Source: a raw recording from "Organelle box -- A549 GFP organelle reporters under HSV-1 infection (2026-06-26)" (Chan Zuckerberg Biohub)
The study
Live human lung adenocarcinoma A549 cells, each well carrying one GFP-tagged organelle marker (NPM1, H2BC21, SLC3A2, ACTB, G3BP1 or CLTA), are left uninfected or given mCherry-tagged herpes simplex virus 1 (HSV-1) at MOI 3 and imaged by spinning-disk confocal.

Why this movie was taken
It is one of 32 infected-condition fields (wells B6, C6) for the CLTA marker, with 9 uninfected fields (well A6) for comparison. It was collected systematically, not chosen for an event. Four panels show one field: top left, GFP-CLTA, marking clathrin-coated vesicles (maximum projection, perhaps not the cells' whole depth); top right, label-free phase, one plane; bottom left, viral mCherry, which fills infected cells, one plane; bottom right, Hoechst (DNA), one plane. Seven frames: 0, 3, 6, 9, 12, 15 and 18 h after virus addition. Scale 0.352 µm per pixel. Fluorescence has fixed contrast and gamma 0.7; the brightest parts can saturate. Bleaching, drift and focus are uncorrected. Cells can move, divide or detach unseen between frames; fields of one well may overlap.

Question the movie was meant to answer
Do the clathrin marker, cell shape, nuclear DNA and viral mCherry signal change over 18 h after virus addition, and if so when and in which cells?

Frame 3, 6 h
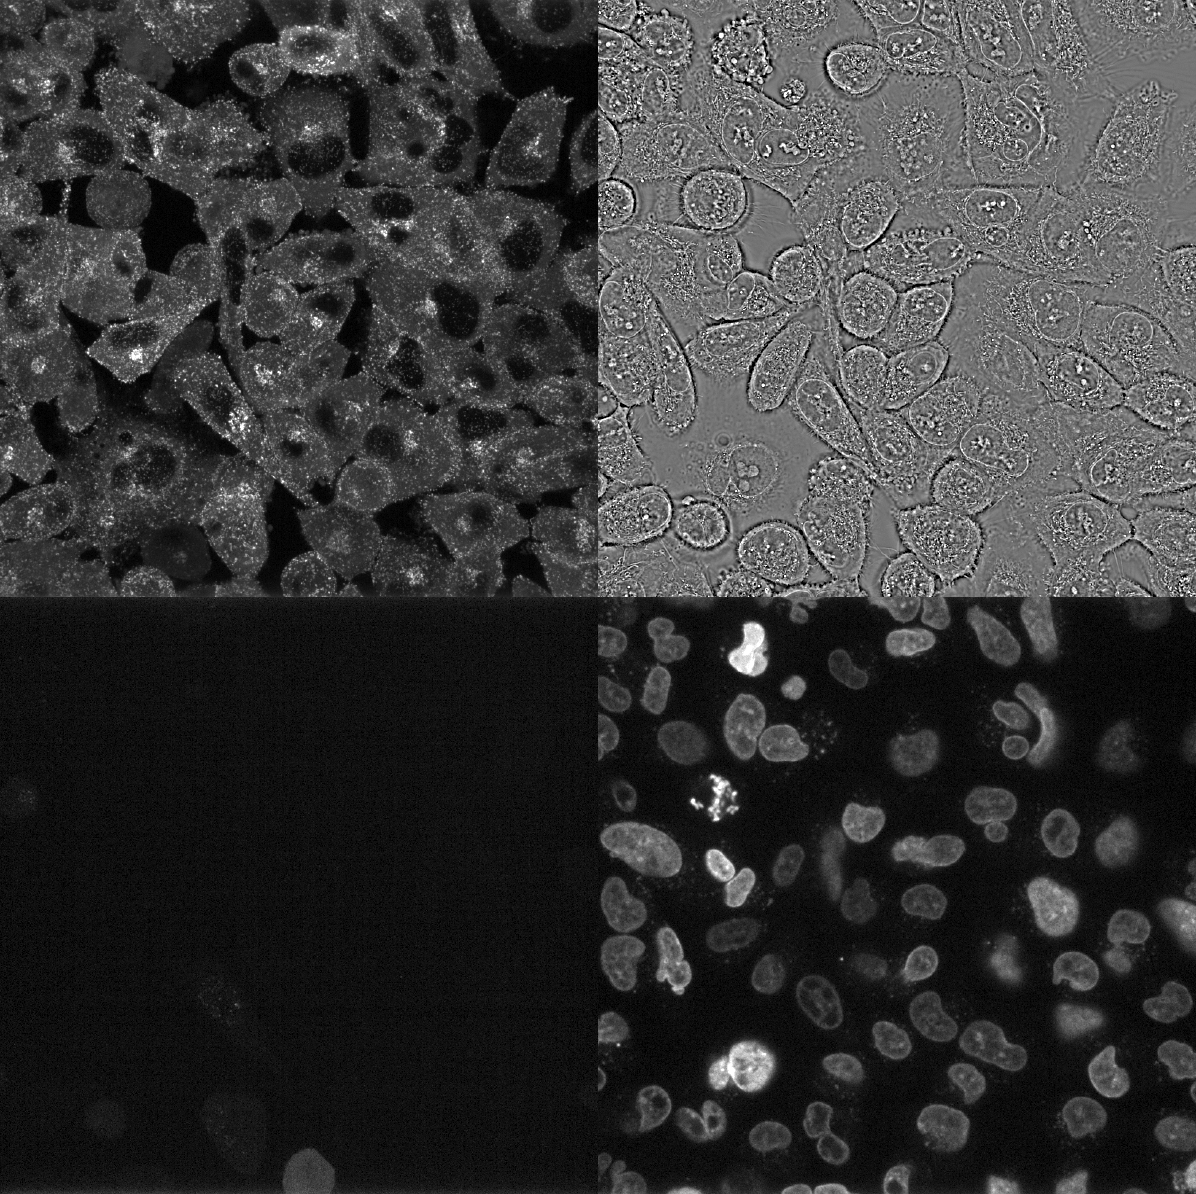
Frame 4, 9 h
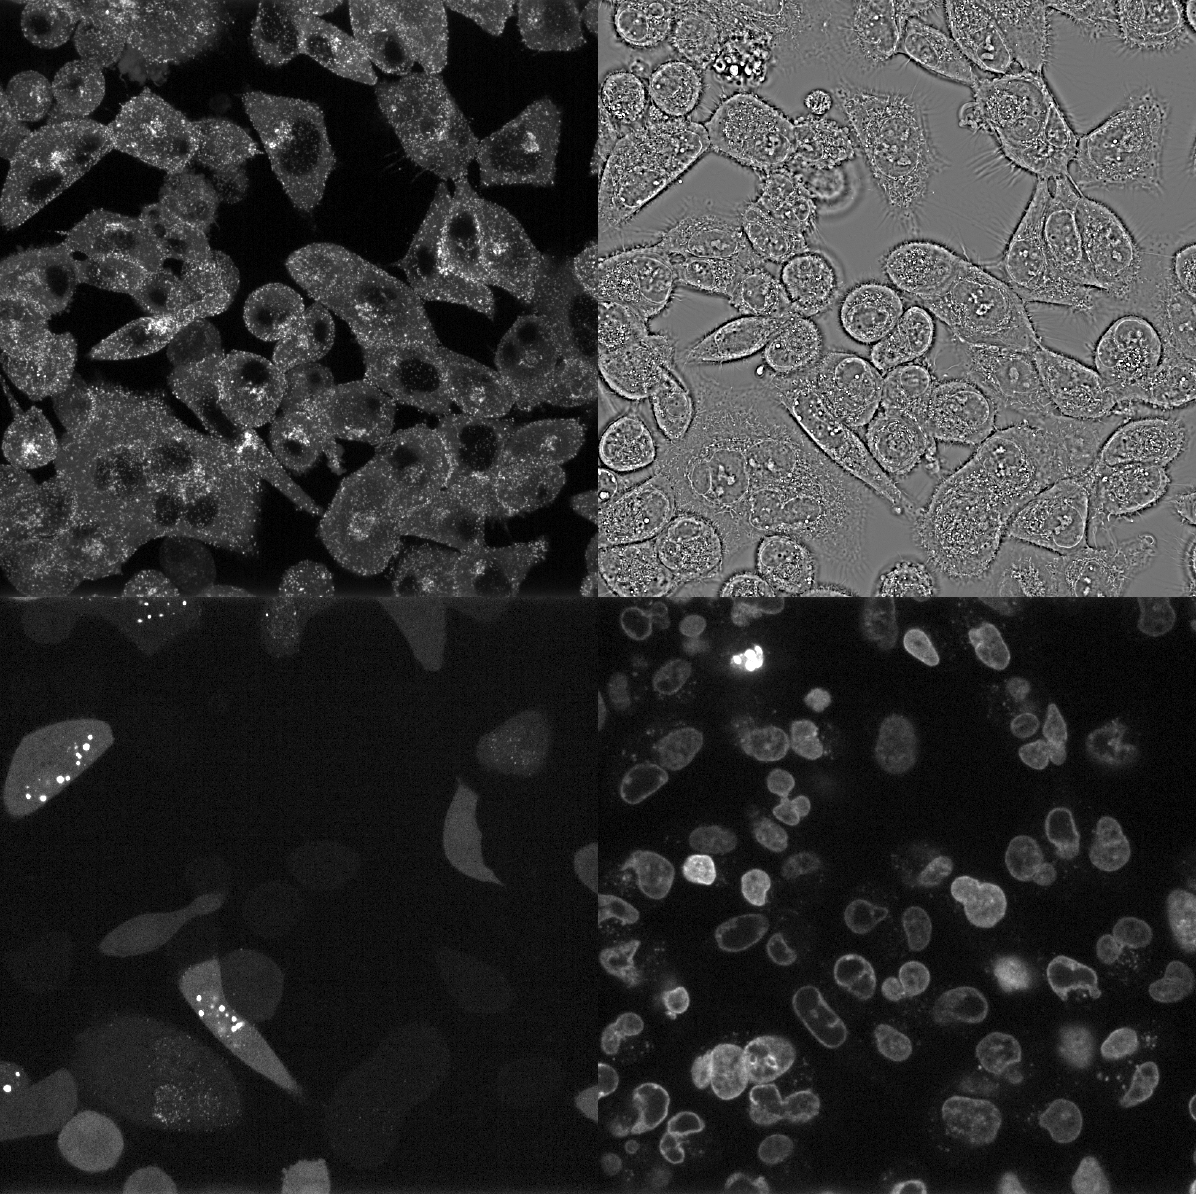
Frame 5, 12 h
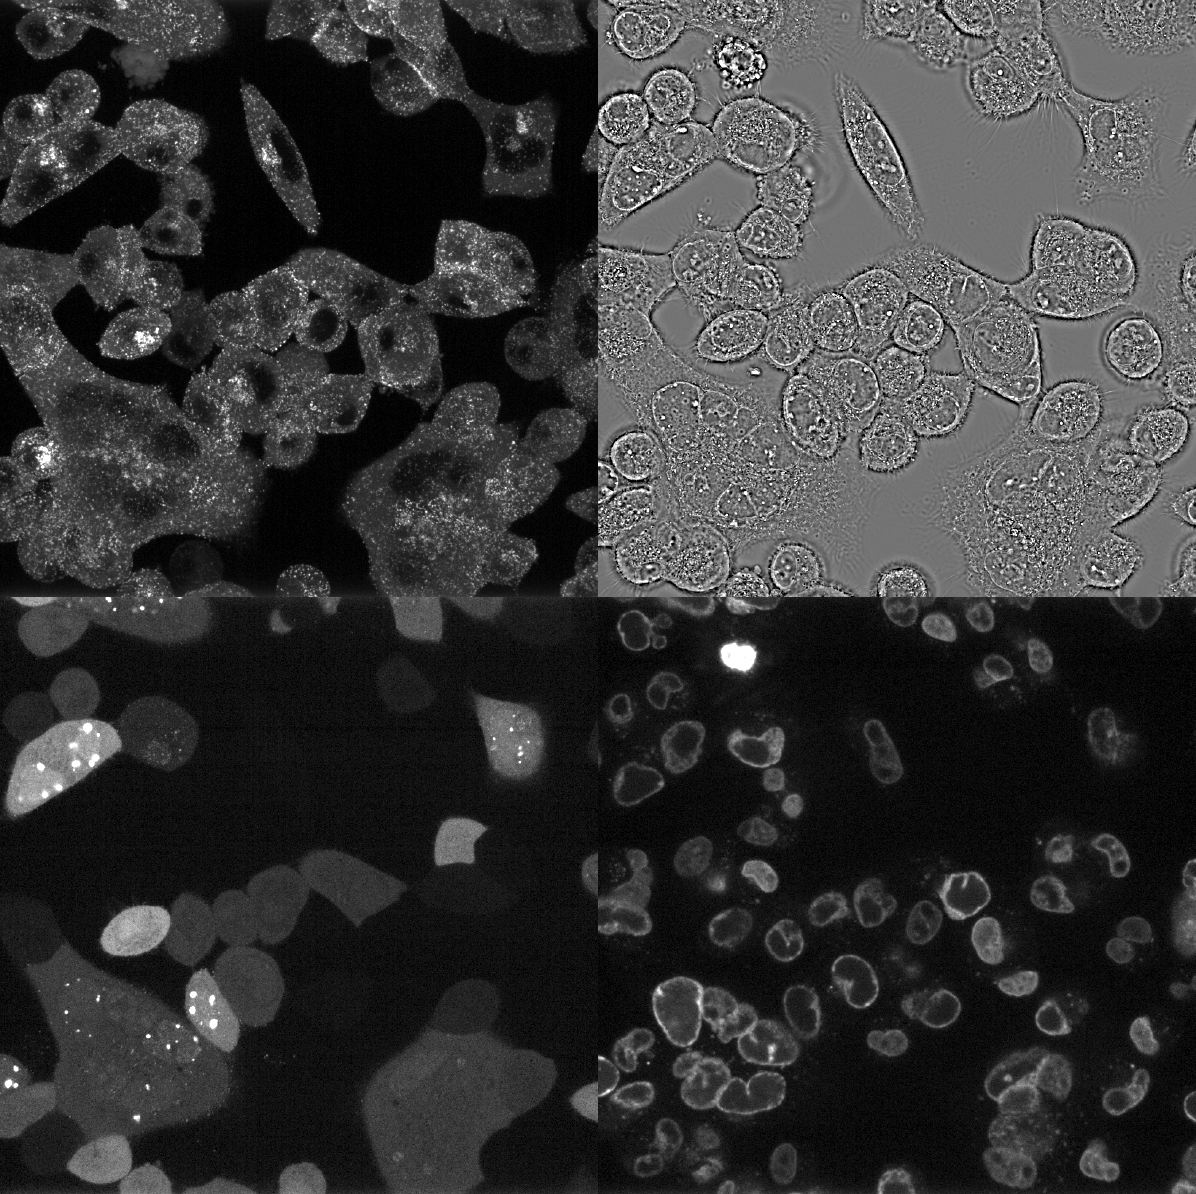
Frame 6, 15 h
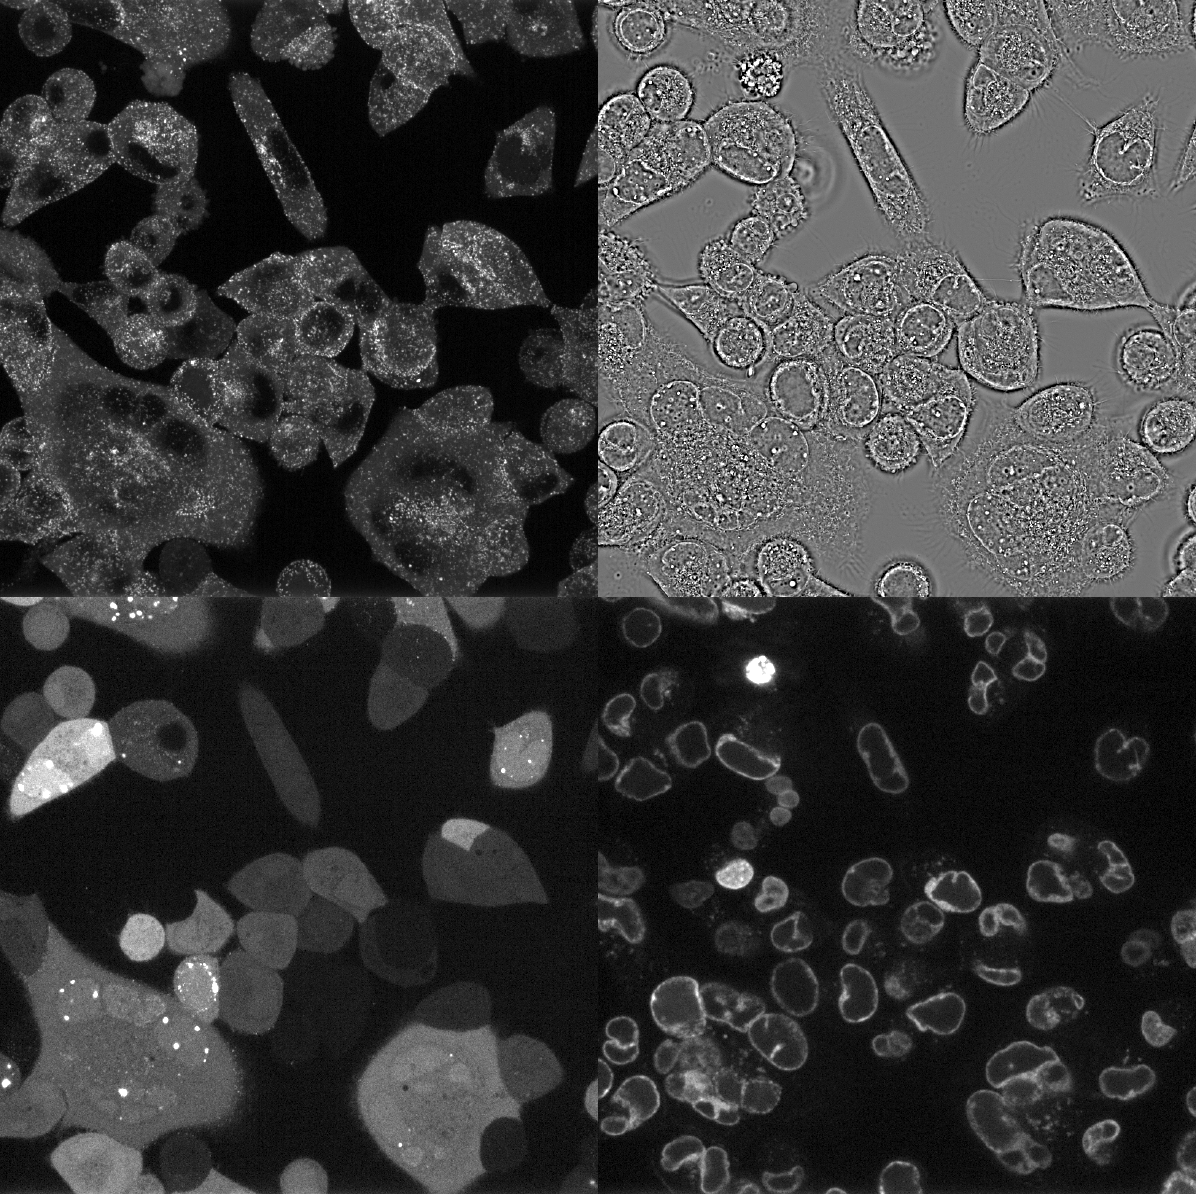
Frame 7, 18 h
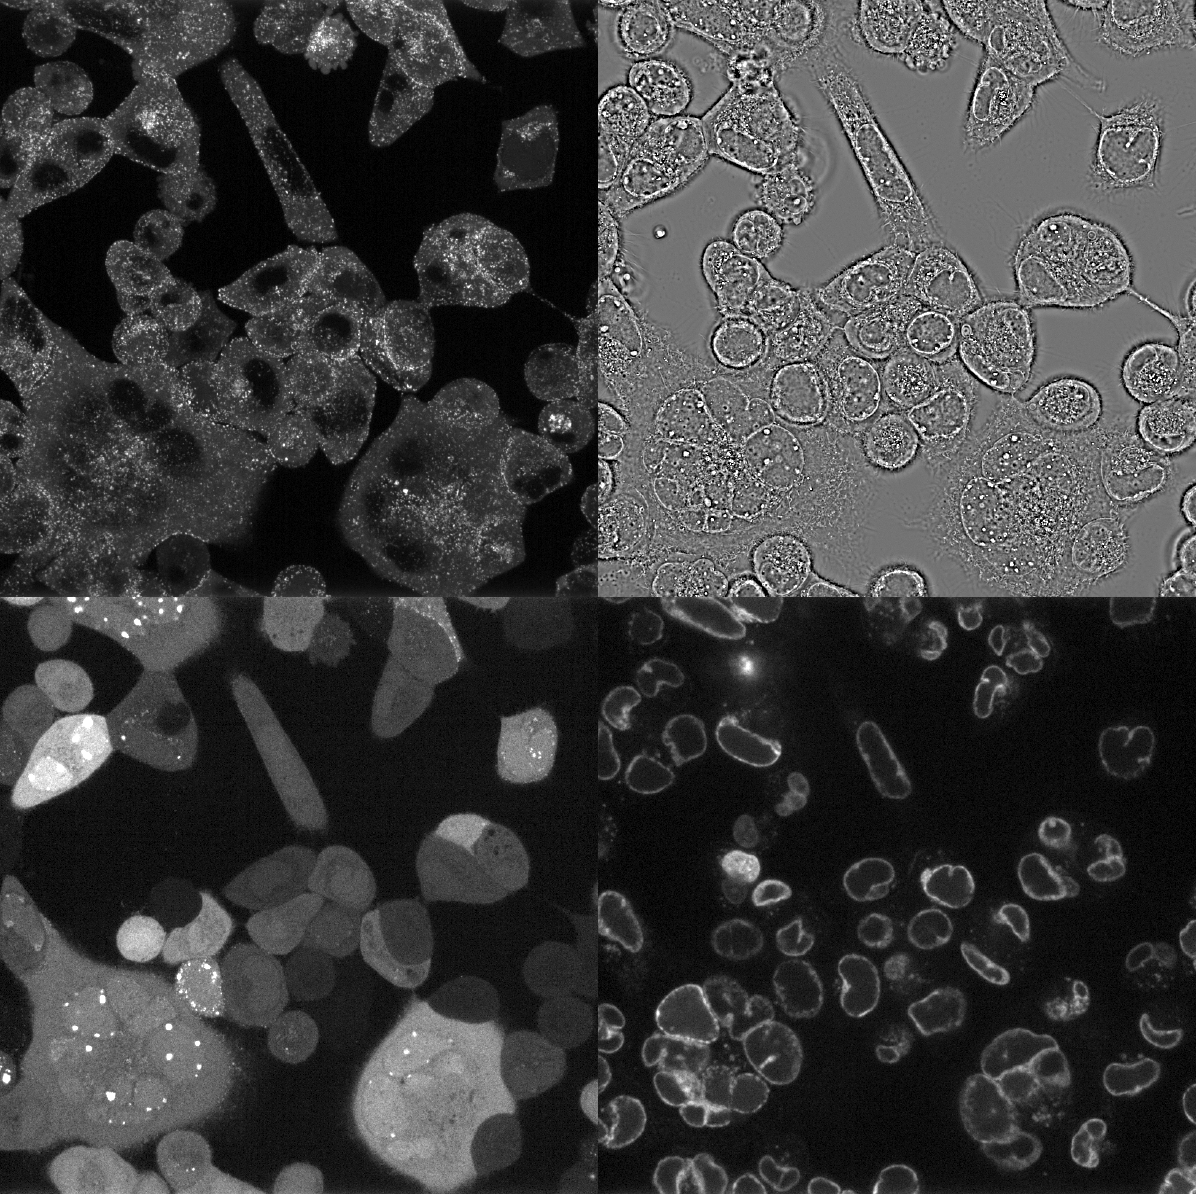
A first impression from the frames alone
Nuclear reporter spots pass through stages in one cell: fine puncta, a few large bodies, then many small peripheral spots. In one cell that can probably be followed by position, the first mCherry at 6 h is a cluster of fine puncta with little cytoplasmic signal. These give way to a few large bright bodies at 9-12 h, then to many small spots arranged around the nuclear edge at 15-18 h, as the cell contracts. Passive reporter aggregates would be expected to persist or coarsen, so the late change suggests that the bodies disassemble or that their contents are redistributed toward the nuclear periphery. Capsid assembly sites followed by movement to the envelope is one guess. Some fluorescent tags on VP26 aggregate in nuclei (PMC3432071), but the tagged protein here is unknown.

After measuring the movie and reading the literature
Viral nuclear bodies grow; later break-up unproven
In one herpes-infected lung cell, fine fluorescent dots in the nucleus became a few large bodies and later appeared with many small spots near the nuclear edge, but a single focal plane cannot show that the large bodies broke up, and only the first change was seen in other cells.

The test that this claim most needs, a z-stack showing whether the large bodies persist out of plane, cannot be run: viral mCherry was recorded as one slice. The position test, which can be run, did not hold up.

HSV-1 pushes host chromatin to the nuclear rim while viral structural proteins accumulate inside. The first reader saw spots in one nucleus pass through three forms and suggested disassembly or movement to the envelope.

In that one cell the images do show the forms. At 6 h there are faint puncta; at 9-12 h a few large bodies, also bright in phase; at 15-18 h more and smaller spots around an empty centre, inside the Hoechst rim. Between 12 and 18 h median object area falls from 4.1 to 1.0 µm², and from 6.8 or 6.0 to about 1.1 µm² at two fixed thresholds.

Several measurements go against the dramatic reading. Objects over 4 µm² do not vanish (4, 3, 6 at 12, 15, 18 h), although some may be merged rim spots. Intensity peaks sit closer to the rim than chance at 18 h (p=0.007), but one point per object gives p of 0.05-0.33, and the outer 2 µm is not enriched in spot signal. The empty centre (0 of 12 objects deeper than 4 µm at 18 h) is already suggested at 12 h (0 of 5). Small spots also increase in other cells.

Could the single-plane excerpt have produced it? Not by field-wide defocus: a neighbouring nucleus keeps compact bodies in the same images. But the cell rounds up and its nuclear section grows from about 190 to 268-289 µm², so a different level of this nucleus may be in plane. Saturation and 3 h gaps block a mass balance and tracking of individual bodies.

The first step is common among spotted cells: 4 of 4 comparison groups with a measured earlier frame, plus one by eye. The complete order is absent from 0 of 6 becoming positive, in three other infected movies and this one; that is, no comparison group showed it. One uninfected movie has no bodies.

Coalescence into large bodies resembles the grainy-to-aggregate series for tagged VP26 in PMC3432071, whose aggregates often lacked capsids. The tag here is unnamed, so this identity, like capsid assembly or egress, is inference. What would be new is only late break-up, in one cell and untested in depth; a live 2008 study could not be checked. I rate genuine break-up at about 0.3 for this cell and 0.15 as a wider finding.

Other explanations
1. Plane change or nuclear rolling: large bodies persist above or below and the plane meets other spots at the rim. For: single plane, larger section, rounding, falling in-plane signal. Against: neighbour unchanged; more objects, not just fewer. About 0.4.
2. Addition, not break-up: new small rim spots form while old bodies persist or cluster at the edge. For: small objects also increase beside persisting large bodies in other cells (C_6_9 left edge 0, 4, 7; main right cell 8, 9, 14 at 12, 15, 18 h), and large objects remain here. Against: the four separate round bodies of 12 h are no longer recognisable in plane. About 0.25.
3. Passive displacement by a swelling replication compartment explains an empty centre and is compatible with any of these; preferred to directed movement.
4. Capsid assembly sites followed by egress (the first reader's guess): no capsid marker; PMC3432071 found such aggregates often lack capsids. About 0.05-0.1.
5. Identity as chaperone or newly-synthesised-protein domains (VICE/NPD): phase-dense and at compartment edges; no marker here. About 0.15.
6. Cell swap about 0.05. Cytoplasmic vesicles unlikely: spots are inside the Hoechst rim.

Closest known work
Nearest: PMC3432071 (opened; figures not seen): VP26 nuclear patterns none, single, grainy, aggregate over 4-12 h in fixed Vero cells; GFP-VP26 aggregates in 25% of nuclei at 6 h and 70% at 10 h; EM shows amorphous material often without capsids. Same: fine/grainy to large nuclear bodies. Differs: fixed populations; the passages I read report no later break-up or rim redistribution; mRFP tags aggregated least. What is left as new is only the unproven late stage, in one cell.
PMC8673650 (opened in part): live VP26-mCherry and Hoechst at 4, 8, 12 h; more capsids in marginal chromatin by 12 h, with nuclear growth. Differs: single capsids.
PMC5051704 (opened in part): phase-dense newly synthesised protein domains at replication compartment edges, which persist. Differs: marker, early times.
PMC12204162 (opened in part) and PMC2752995 (abstract only): VICE domains, different markers.
PMC12716837 (opened in part): eYFP-VP26 and nuclear capsid clusters in mutants; fixed time.
PMC7948757 (opened in part): live staging with ICP0 and gC; no such bodies in the passages read.
De Oliveira et al. 2008 (cited by PMC3432071, not available here): live HSV-1 compartments; not checked and could contain the sequence.

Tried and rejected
An automatic Hoechst-rim tracer failed at 9 h (10 µm² outline) and was partial at 6 h; hand outlines replaced it. The peak-based peripheral shift (18 h p=0.007) was rejected as a robust result because one saturated body gives several peaks; one point per object, with the outline shrunk or grown by a pixel, removes it in most settings. Peak counts were likewise rejected as evidence for uniqueness: they rise in other cells (C_6_9 pair left 4, 15, 23, 30; B_6_8 lower syncytium 0, 51, 79). Median area also falls in B_6_3 top (5.5 to 1.7 µm², 15 to 18 h), but its large bodies persist (5 then 4 over 4 µm²), so not counted as a repeat. Only in the main right cell did large bodies fall from 1 to 0 at 15 h, then return to 2; B_6_8 upper right went from 2 to 1. Saturation rules out a mass balance. One script failed on array sizes.

